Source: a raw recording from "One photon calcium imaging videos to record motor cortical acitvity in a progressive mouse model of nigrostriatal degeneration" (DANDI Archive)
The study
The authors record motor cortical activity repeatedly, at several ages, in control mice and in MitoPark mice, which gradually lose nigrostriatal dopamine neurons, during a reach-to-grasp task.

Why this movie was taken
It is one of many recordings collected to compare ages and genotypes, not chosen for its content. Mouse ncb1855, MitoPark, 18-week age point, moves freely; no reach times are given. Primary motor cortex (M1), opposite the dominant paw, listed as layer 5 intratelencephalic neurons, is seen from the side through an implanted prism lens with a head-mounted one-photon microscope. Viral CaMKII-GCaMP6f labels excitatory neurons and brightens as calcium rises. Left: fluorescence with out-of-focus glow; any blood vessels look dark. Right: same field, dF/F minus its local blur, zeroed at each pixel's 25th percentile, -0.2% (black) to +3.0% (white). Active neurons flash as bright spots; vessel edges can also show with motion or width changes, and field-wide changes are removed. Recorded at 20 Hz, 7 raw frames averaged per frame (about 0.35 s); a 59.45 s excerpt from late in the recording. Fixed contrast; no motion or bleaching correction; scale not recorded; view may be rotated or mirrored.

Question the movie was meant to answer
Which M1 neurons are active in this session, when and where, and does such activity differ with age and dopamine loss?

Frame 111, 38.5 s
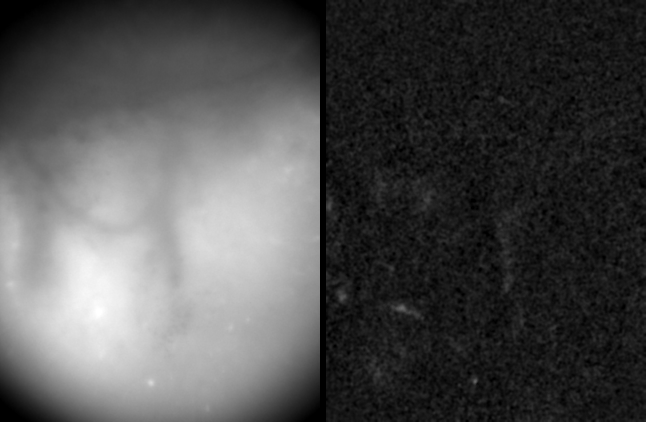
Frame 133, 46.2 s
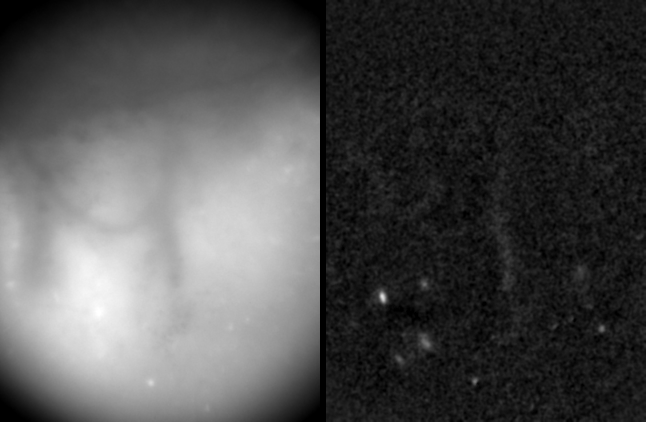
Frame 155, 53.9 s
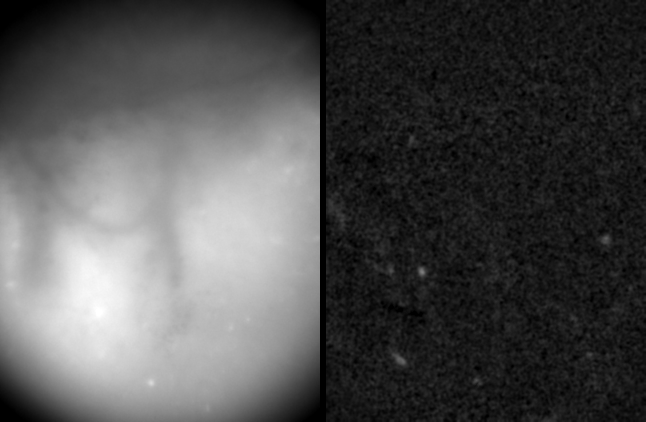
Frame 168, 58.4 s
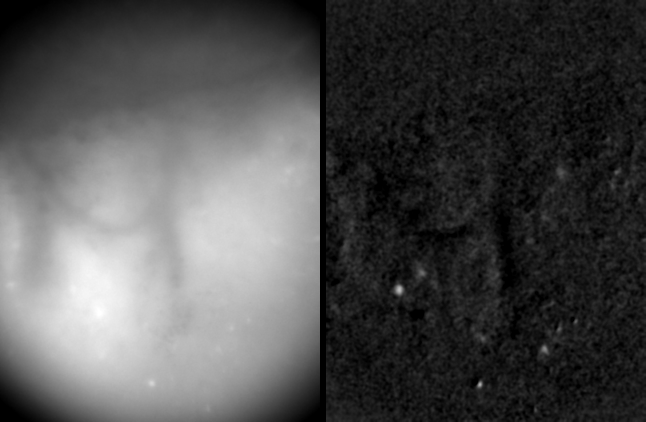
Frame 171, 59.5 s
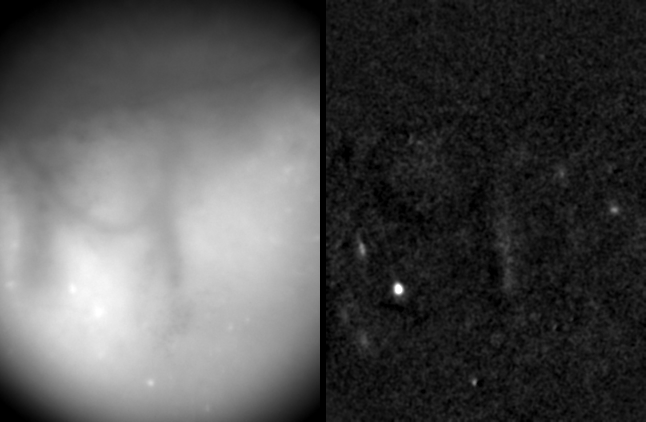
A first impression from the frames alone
A thin line switches from a raised to a lowered state near 43 s and does not return. Frames: the streak is raised, at varying strength, up to 42.3 s. By 46-47.6 s the same bent path is darker than its surroundings, and it stays so to the end, including when the tissue is still. Inference: the raised state fills about 70% of the excerpt and zero is each pixel's 25th percentile, so zero sits near the boundary between the two states. The unusual event may therefore be the darkening, not the brightness. One small vessel segment may have gained red cells or widened at about 43 s, either as a stall ended or as a new local rise in blood content. Established: haemoglobin absorbs excitation and emission light, and capillary stalls lasting seconds are known in awake mice. A calcium indicator movie may thus report a single-capillary flow event beside firing neurons.

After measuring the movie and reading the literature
A tiny brain vessel darkens mid-recording
In a movie made to watch neurons fire, one thin line, already slightly darker than the tissue around it, darkened along its length within about two seconds and stayed dark for at least 13 seconds, as expected if a small blood vessel filled with red blood cells, though blood itself was not labelled.

Untested first: blood was never labelled and the rest of the session was not available, so the vessel identity and the mechanism are inferred.

The change itself is real. One line falls by 0.86% near 43 s; none of 622 copies of its path placed elsewhere falls by more than 0.23%. It survives registration of the surrounding patch alone, with no blur subtraction and no percentile zeroing (-0.66%), where movement and sharpness predict +0.04%. The low state holds from about 46 s to the end of the excerpt.

The reader's suspicion about the display was right. Against its own flanks the line is not a bright process: it is a faint dark dip from the start, palest at 33-41 s, then two to three times deeper. It also narrows, which speaks against simple widening. The fall passes from right to left in roughly 1.5 s. With the ends, where cell bodies intrude, excluded, none of 200 simulated simultaneous drops is as steep, and 1% are for a neighbouring choice of range; these odds assume independent frames and are optimistic.

Could processing have made it? The 25th-percentile zero explains why the early state looked bright, but not the step. Averaging seven frames blurs timing to 0.35 s and cannot create a lasting change. The 60 s excerpt does hide whether the line had switched before or recovered later.

Two comparisons lean towards a vessel. In the same mouse four weeks earlier a steady thin dark line lies in the corresponding place, matched by eye; 1.2% of 246 other places give a line as deep and straight, 8.9% one as deep. In one control mouse a short dark line deepens by 1.4% for about 12 s and returns. That makes 2 of 6 movies, one line each, and gives no sign that dopamine loss is needed.

Evidence against: patch sharpness rises 1.8% after the step, the amplitude is 1%, active cell bodies sit at both ends, and the upper-left arch vessel darkens slowly over the same period, leaving room for a wider vascular change. A neurite losing tonic calcium is the main rival (about 20%). I put a vascular origin at about 70% and red-cell filling at about 55%; start or end of a stall cannot be decided.

The source preprint, read in passages, treats these recordings as neuronal and I found no vascular passage. Capillary stalls of seconds are established with labelled plasma (PMC10495839). This is a new case of a known kind; only the label-free readout in routine recordings may be new. A plasma dye with line scans in the same vessel would decide it.

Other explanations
Dendrite or axon losing tonic calcium: about 20%. For: active somata lie at both ends, paleness at 34-38 s partly follows a 5% somatic transient, and a fading bright process over a dark vessel would also narrow the dip. Against: signal is below the flanks before and after, no fast-rise event runs along the whole line, the decline crosses the line over about 1.5 s, and no soma shares the step.

Vessel widening: about 12% (the remainder of the roughly 70% vascular reading includes this and unspecified vascular changes). For: the upper-left arch vessel slowly darkens in the same period. Against: the dip narrows and the arch bottom does not follow. Widening below optical resolution is not excluded.

Motion, focus or display artefact: about 7%. For: patch sharpness rises 1.8% after the step, and better focus would deepen and narrow a dark line, as seen. Against: shift plus sharpness predict +0.04% against -0.66% measured, 0 of 622 other paths step alike, and a focus change should not sweep along the line. Percentile zeroing makes the early state look bright but cannot make the step.

Bleaching: about 1%; the fall takes seconds and is local.

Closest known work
Nearest: PMC10495839 (opened in passages). Bessel two-photon imaging with labelled plasma; spontaneous capillary stalls, most under 8 s; stalls of about 8 s or longer in 5.24% of capillaries of the younger mice over 10-min records. Same: a single-capillary change lasting seconds. Differs: dye contrast and directly seen stationary cells; here no label, one photon, only net darkness. What is left as new is only the readout: a step along one dark line in a routine one-photon GCaMP prism recording.

PMC12340613 (opened in passages): stalls lower local oxygen. Same event class, other method.

PMC12119086 (opened in passages): haemodynamic occlusion alters activity-independent GFP signals in mouse cortex. Same: blood absorption changes fluorescence. Differs: vessels shading tissue, not one segment switching.

PMC9036719 (opened in passages): miniscope imaging of vessels with injected fluorescent dextran. Same instrument class; needs a label, after injury.

PMC7384547 (opened in passages): CNMF-E gives non-neuronal false positives; the passages read do not single out vessels.

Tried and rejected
Whole-field motion and local shift plus sharpness do not account for the step, although sharpness did change. Generic step elsewhere: 0 of 622 paths. Widening: profile fits narrow instead. 'Bright line' reading: the profile is dark or flat throughout. First front fit over the whole length failed (r -0.51); repeated on x 58-90 and with ends excluded. 14-week line: dip depth alone is not unusual (8.9% of places). Link to dopamine loss: not testable with 2 events, one of them in a control. Trigger by the 34 s soma transient: 9 s gap, n of 1, not claimed. Speed in micrometres not given because the scale is unrecorded.

